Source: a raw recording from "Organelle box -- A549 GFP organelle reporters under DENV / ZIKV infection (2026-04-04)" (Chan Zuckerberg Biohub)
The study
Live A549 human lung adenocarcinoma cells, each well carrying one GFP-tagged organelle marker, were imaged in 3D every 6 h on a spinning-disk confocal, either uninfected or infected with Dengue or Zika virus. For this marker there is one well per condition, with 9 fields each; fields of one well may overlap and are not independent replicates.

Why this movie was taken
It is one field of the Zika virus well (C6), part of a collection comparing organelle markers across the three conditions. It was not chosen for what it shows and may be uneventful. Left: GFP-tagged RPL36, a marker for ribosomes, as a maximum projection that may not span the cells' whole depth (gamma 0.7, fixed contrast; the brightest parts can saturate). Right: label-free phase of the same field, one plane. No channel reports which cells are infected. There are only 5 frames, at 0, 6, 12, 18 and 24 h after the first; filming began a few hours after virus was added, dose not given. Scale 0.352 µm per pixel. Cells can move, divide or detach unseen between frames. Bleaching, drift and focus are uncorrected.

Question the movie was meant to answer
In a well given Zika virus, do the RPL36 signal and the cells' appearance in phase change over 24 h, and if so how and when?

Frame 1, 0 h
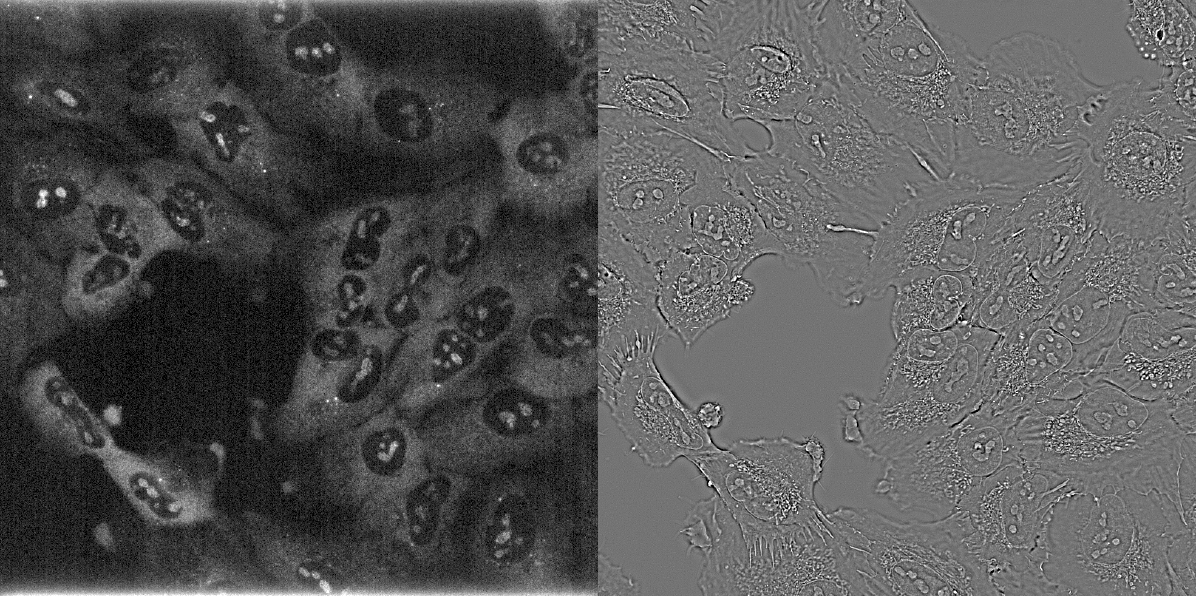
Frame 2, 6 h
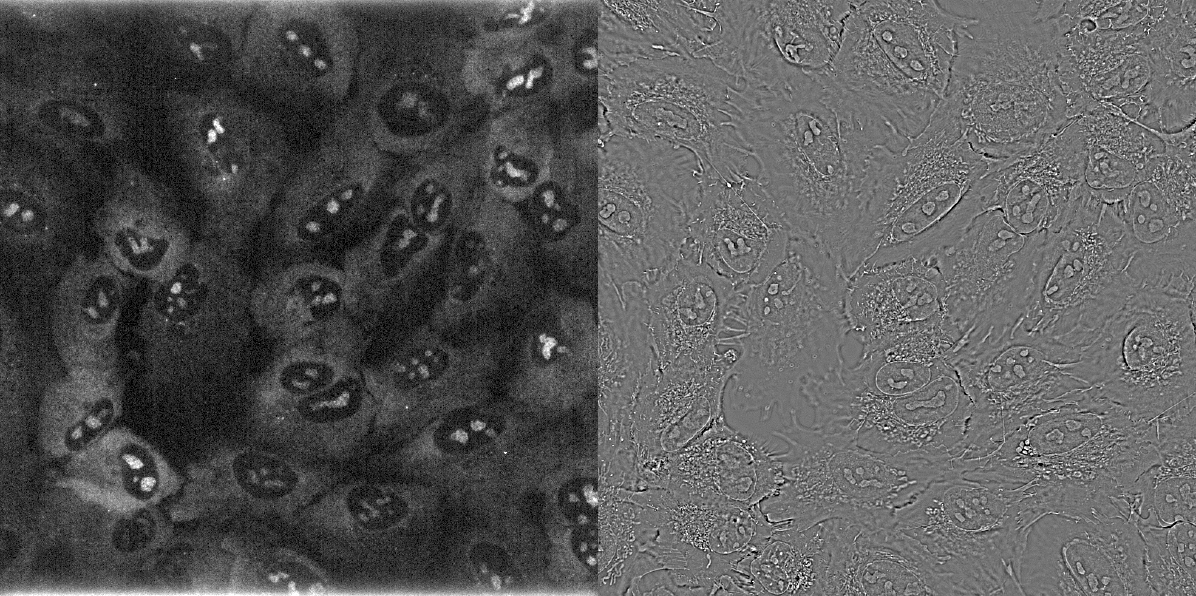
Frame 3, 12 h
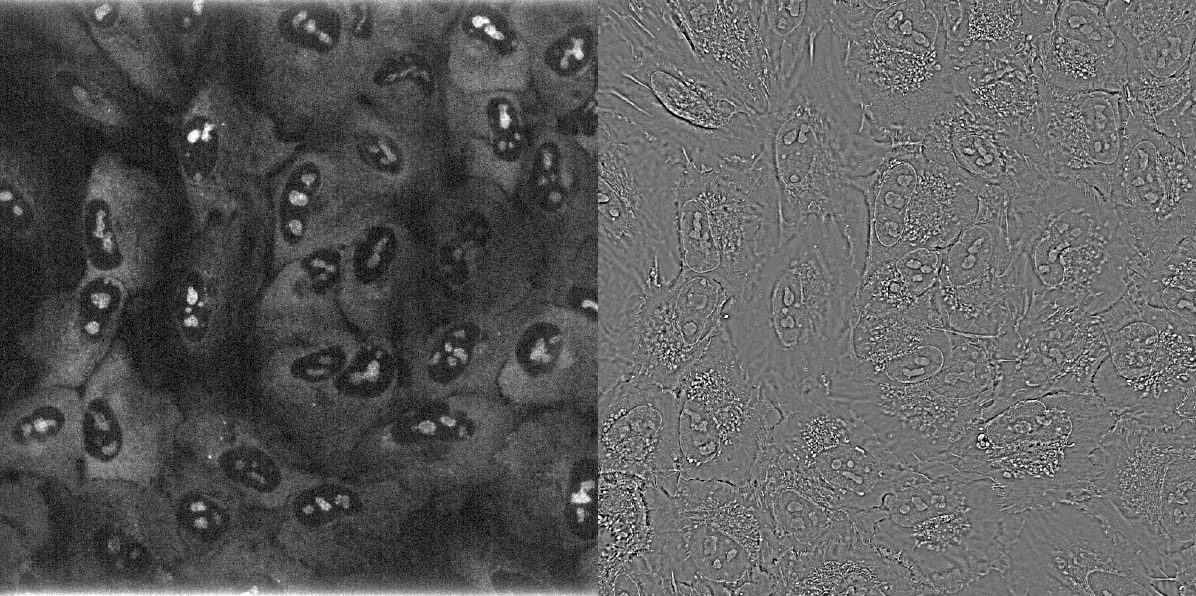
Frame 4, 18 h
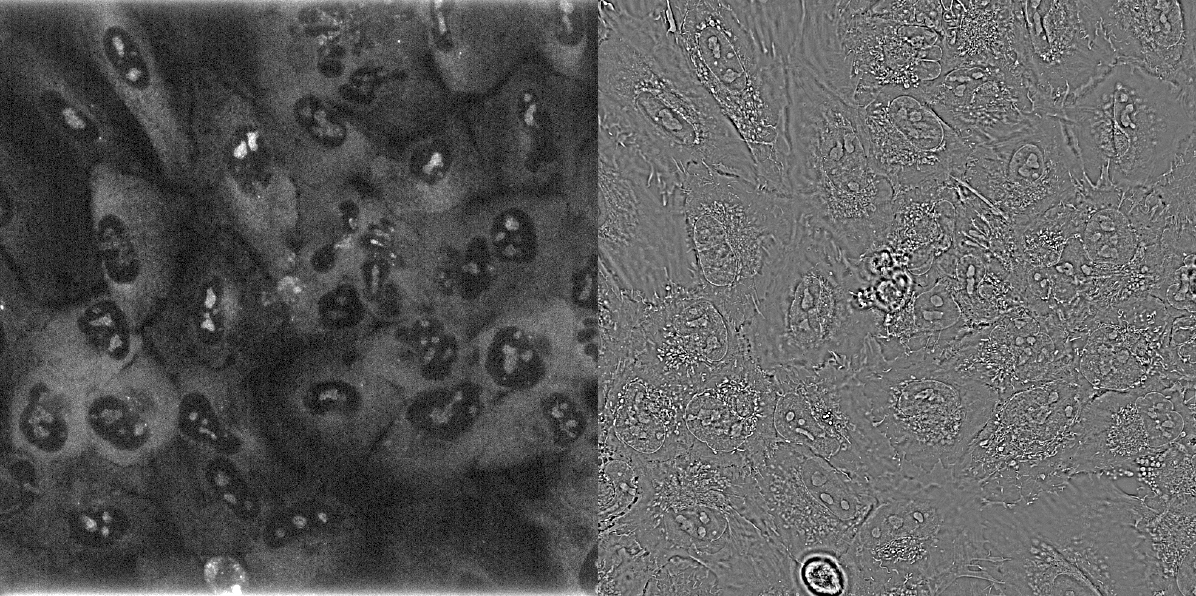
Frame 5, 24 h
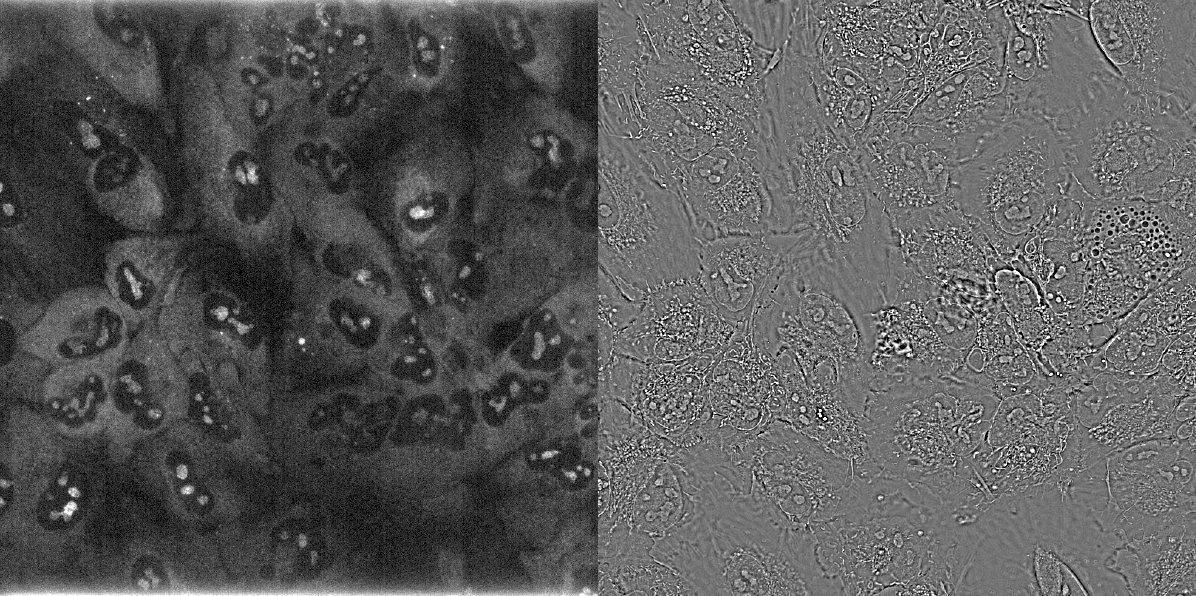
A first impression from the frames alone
A cell packed with round, fluid-like vacuoles has no distinct RPL36 nucleus or nucleoli. Frames: at 24 h phase shows many smooth, round vesicles about 2 µm across in one cell, absent at 18 h. RPL36 there is a diffuse haze with no dark nucleoplasm and no bright nucleoli, unlike almost every other cell. The vesicles also leave no obvious holes in the RPL36 haze, although 2 µm is well above pixel size; the projection or an underlying cell could fill them in. Established knowledge: Zika can cause ER-derived vacuolation and a paraptosis-like death. Inference: massive vacuolation with nuclear breakdown or displacement is possible within one 6 h interval. Swollen endosomes or macropinosomes, or a vacuolated cell lying above another layer, also fit.

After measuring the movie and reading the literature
Vacuole-filled cell without visible nucleus in Zika-treated well
One cell in the Zika-treated well filled with small fluid-like bubbles by the last frame and showed no clear nucleus in the ribosome image, but the bubbles do push the ribosome marker aside, and vacuolation is already a known effect of Zika virus.

The tests that would settle the nucleus and the cause (z-planes, a DNA channel, infection and membrane markers) could not be run. What follows concerns one cell in one frame; it was found in none of five other movies.

At 24 h this cell contains an arc of smooth, round, phase-dark vesicles. The same detector in the same region finds 52 at 24 h and 0, 1, 0, 0 in the four earlier frames. Their median width is 1.2 µm and the largest are about 2.4 µm. They look like fluid vacuoles, because dense structures are bright in this phase reconstruction (inference).

The cell also lacks a distinct RPL36 nucleus. Its brightest central spot is 1.4 times its surround, against 2.85 for the nucleus lying there at 18 h and 1.9-6.2 for seven hand-chosen interphase nuclei. This is less unusual than it sounds: 4 of 58 automatically picked peaks in the frame were as faint, and a weak central dip remains. Whether the 18 h nucleus was this cell's is not known.

The claim that the vesicles leave no holes is wrong. The panels are offset by about 2 pixels in all six movies. Once corrected, RPL36 at the vesicle centres is 0.85 of its surroundings (41 of 52 below 1), against 1.01 at random points, 1.02-1.03 at the same places in the two previous frames and 0.975 at 181 other dark dots. In the Dengue field only 2 of 5 larger vacuoles sampled had holes.

A maximum projection could have hidden a dark nucleus by adding signal from above or below; it is less able to hide bright nucleoli within the imaged depth. It cannot create vesicles in the phase plane. Averaging over 52 vesicles shows a mean hole, not one in each. Six-hour sampling hides how the change happened.

Loss of the dark nucleus also occurs in two flat mitotic-looking cells, one uninfected and one in the Zika well at 0 h. Mitosis is a rival the reader did not consider, though no chromosome plate is visible in the target.

I favour a stressed or dying vacuolated cell with nuclear failure (about 40%), over a hidden nucleus (30%), mitosis (25%) and lipid or debris (5%). A role for Zika is untested, and absence from two uninfected fields is weak evidence.

The nearest paper I opened reports strong vacuolation and nuclear alterations in Zika-infected myoblasts; Zika vacuolation is reviewed elsewhere, and A549 cells vacuolate in response to a drug (abstract). What is left as new is one live A549 cell seen with a ribosome marker. The record has no paper.

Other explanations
1) Vacuolated cell in mitosis (about 25%). For: two mitotic-looking cells here stay flat and give dark/bright ratios of 0.74/1.19 and 0.61/1.41, against the target's 0.81/1.41. Against: no chromosome plate in phase; only worm-like bright structures of uncertain nature. Needs a DNA channel; not available. 
2) Nucleus outside the projected depth, displaced or hidden by an overlapping cell (about 30%). For: projection depth is uncertain, the layer is crowded, and a maximum projection can fill a dark nucleus from above or below. Against: vacuoles only about 1-2 µm wide still show holes, so overlying signal is not complete, and nucleoli inside the stack should still show. Needs z-planes; not available. 
3) Lipid droplets or debris on top (about 5%). Against: the vesicles are dark where nucleoli and dense granules are bright, and debris elsewhere is coarse and out of focus. Lipid droplets would also exclude ribosomes, so the holes do not separate this. 
Membrane origin (ER, macropinosome, late endosome) cannot be told: all would exclude ribosomes.

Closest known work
Nearest opened: PMC7508361 (passages): Zika-infected human myoblasts at 48 h show strong vacuolation and nuclear alterations by electron microscopy. Same: vacuolation with a changed nucleus. Differs: cell type, method, proven infection, no ribosome marker. Left as new: only that in one live A549 cell the vacuoles exclude RPL36 and no RPL36 nucleus is visible. 
Monel et al. 2017 EMBO J, PMC5470047: tried, not in the open collection, known only as cited: massive ER-derived vacuolation and paraptosis-like death in Zika-infected HeLa cells, fibroblasts and astrocytes. Same: massive vacuolation. Differs: cell type, proven infection. 
PMC9555206 (passages): Zika vacuoles in neural progenitors; differs in cell type and electron microscopy. 
PMC6971992 (passages): review of Zika ER vacuolation and paraptosis-like death. 
PMC9431523 (passages): A549 with Zika, impedance falls from about 24 h with rounding; same line, none of the returned passages mentions vacuoles. 
PMC5180086 (passages): abnormal mitosis and autophagic vacuoles in Zika-infected neural progenitors; relevant to rival 1. 
PMC9267113 (abstract only): drug-induced methuosis in A549, so A549 can vacuolate without virus.

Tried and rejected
The first vacuole mask was too strict (5 found) and was replaced by a Laplacian detector (52). The unregistered hole test gave a weak dip (0.952) that would have supported the reader; registration reversed it. The Dengue positive control was mixed: 2 of 5 vacuoles with holes. The systematic nuclear test weakened the hand-chosen comparison, and its grid null failed because it included cell gaps. The field-wide dark-blob count also picks up debris, so movies were judged by eye as well, not blind. Bridged spaces around a cell in ZIKV_7 at 24 h were not counted as vacuoles.

